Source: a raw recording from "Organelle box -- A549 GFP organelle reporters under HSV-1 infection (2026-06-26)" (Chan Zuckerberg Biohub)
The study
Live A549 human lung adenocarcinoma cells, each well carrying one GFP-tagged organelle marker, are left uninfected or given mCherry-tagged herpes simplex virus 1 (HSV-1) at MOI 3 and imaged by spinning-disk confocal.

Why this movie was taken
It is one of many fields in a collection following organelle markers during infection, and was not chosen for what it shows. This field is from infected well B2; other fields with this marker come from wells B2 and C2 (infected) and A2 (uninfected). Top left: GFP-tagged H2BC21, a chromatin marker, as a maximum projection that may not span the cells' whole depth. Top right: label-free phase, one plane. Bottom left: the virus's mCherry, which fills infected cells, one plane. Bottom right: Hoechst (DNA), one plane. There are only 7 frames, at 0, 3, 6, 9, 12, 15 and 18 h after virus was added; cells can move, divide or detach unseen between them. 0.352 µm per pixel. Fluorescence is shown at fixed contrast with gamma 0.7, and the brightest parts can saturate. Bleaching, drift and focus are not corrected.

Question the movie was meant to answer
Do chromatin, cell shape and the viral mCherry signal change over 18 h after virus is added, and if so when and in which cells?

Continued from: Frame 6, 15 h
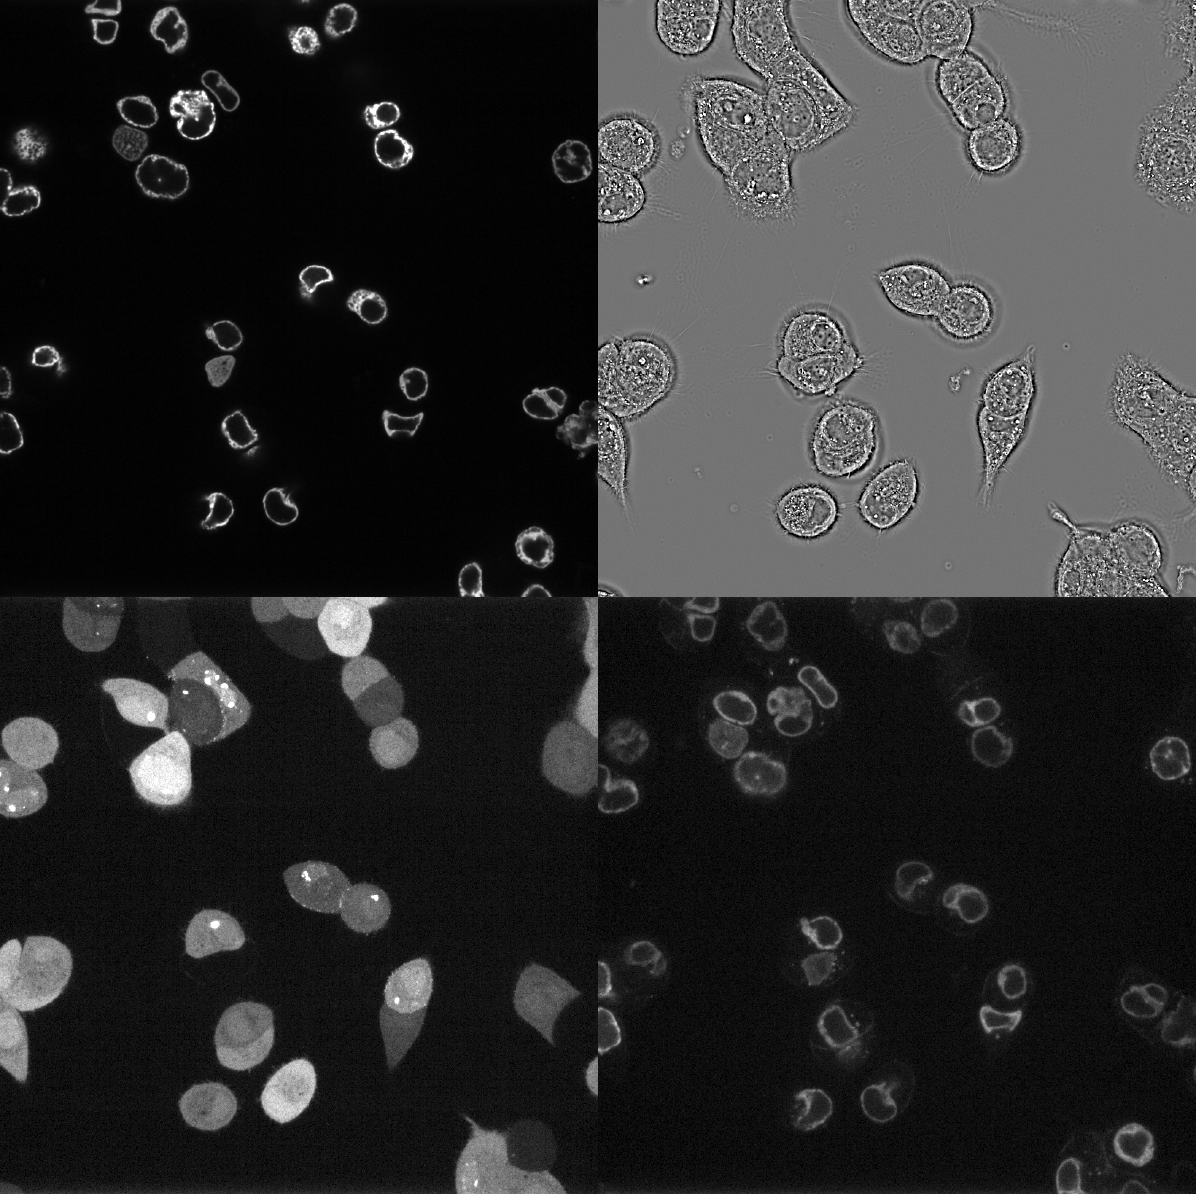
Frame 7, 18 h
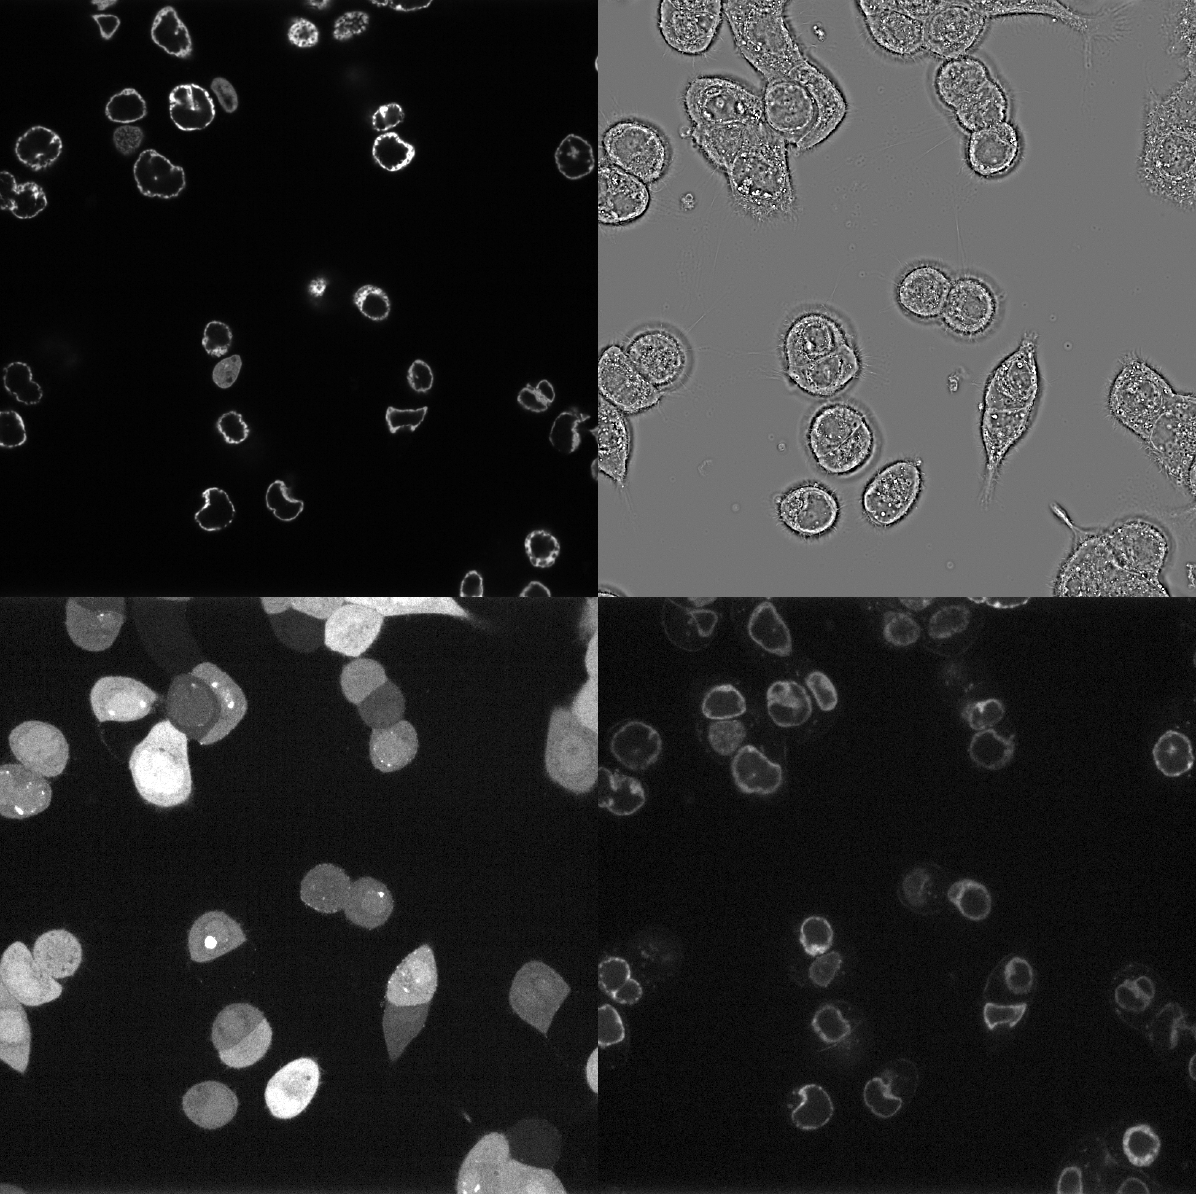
By 18 h, viral replication has probably reorganised almost every nucleus, while changes in cell shape and, in most cells, mCherry have become modest. Late starters are the exception: the right-edge cell's mCherry nearly doubles. The clumped sheet nucleus has cleared further, leaving rim chromatin and an inward tongue, yet its cell stays dim, so chromatin displacement and reporter level are only loosely coupled. The brightest cells have brightened into saturation, and several still show, as since 9 h, roughly 1.2 to 1.4 times more mCherry over the nucleus than in the surrounding cytoplasm, suggesting partial nuclear accumulation. The elongated nucleus beside the clumped one now looks filled with H2B, but its Hoechst rim persists, so this is probably a different slice rather than recovery.

The upper left-edge nucleus is sharp again but its puncta have not returned, so dispersal now looks likelier than focus change. The round cell below the upper-right pair has a few small puncta again, and the cell above the former triangular one has enlarged its punctum. The left central cell rounded up again as its H2B shrank to a small patch and its Hoechst blurred; its nucleus probably rose out of depth, which could also hide its lost puncta.

Sharp mCherry borders persist, arguing against fusion, and no clear lysis is visible. The former triangular cell and the mottled sheet cell still lack cavities and mCherry, so they probably escaped productive infection.

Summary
HSV-1 replicates in the nucleus, where, in other work, growing replication compartments push H2B-marked host chromatin to the edge (PMC6832731). At 0 h these A549 cells were spread, mCherry-negative and mostly had mottled H2B. By 3 h about nine outlines had rounded, a few nuclei had cavities, and two cells were faintly but detectably mCherry-positive, with traces in two more outlines. By 6 h many nuclei had H2B and Hoechst rims around large spaces, about twenty cells showed mCherry, and the cells made their largest retreat from the substrate. From 9 to 15 h, cavities merged or enlarged while late nuclei opened theirs, and most cells became positive at very different levels, probably reflecting staggered starts. By 18 h almost all in-focus nuclei had marginal chromatin, and the brightest cells had brightened further. Many cells stayed rounded, although some re-extended and others remained spread. Neighbours kept sharp mCherry borders, giving no sign of fusion, and no clear lysis was seen, but countable nuclei fell from about 39 to 29. Two cells kept mottled chromatin without detectable mCherry. Replication itself was not labelled, so it is inferred from chromatin and mCherry.

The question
Yes, all three change. Chromatin withdraws in a few nuclei at 3 h, many at 6 h and nearly all by 18 h. Rounding starts by 3 h but is variable and reversible; the area covered by cells falls from about 61% to 42% of the field, with the largest drop between 3 and 6 h. mCherry is faint in two cells at 3 h, common at 6 h and still rising at 18 h. Order varies: the left cell of the central pair had cavities at 6 h with only a trace of mCherry, whereas the cell above the former triangular one rounded before showing either sign. Three uninfected fields argue that infection is the cause: their cells stayed mCherry-negative and mostly mottled and spread, covered area rose to about 74 to 89%, and nuclei increased from 35 to 38 to between 51 and 60, with mitotic figures, none of which were seen here. Two other infected fields changed like this one. Total H2B signal fell by about two thirds here but rose in controls, yet the negative triangular cell's nucleus also lost about half its signal on rounding, so limited imaging depth explains at least part of that loss. Three-hour gaps hide order and losses, and focus changes obscure some nuclei.

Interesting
1. Two cells stay mottled and mCherry-negative at 18 h beside bright neighbours. They may have received no infectious particle, as expected for about 5% of cells, or infection may have aborted: in human fibroblasts at MOI 2, only about half became positive for a viral protein in the primary infection although nearly all met viral genomes (PMC6570482). That they escaped productive infection is fairly likely; the reason is unknown. Staining for incoming genomes and ICP4, with longer imaging, would separate these.

2. Rounding can precede visible cavities and mCherry, and the right-hand pair re-extended while infected. Early viral signalling may relax adhesion temporarily. Handling or light stress now looks unlikely, because uninfected cells imaged alike kept spreading, unless their wells were handled differently. The sequence is clear, the mechanism uncertain. Mock and UV-inactivated virus under matched imaging, with focal-adhesion and actin markers, would test it.

3. mCherry puncta over nuclei appear, cluster and vanish, while one beside the former triangular cell enlarges. Several large ones coincide with refractile bodies inside the nuclear outline, favouring dense nuclear assemblies of viral protein or fusion-protein aggregates. Their changeability is fairly certain and a nuclear location is likely for some; their identity is not known. Fast z-stacks, photobleaching recovery and co-staining for ICP8 and capsid protein would help.

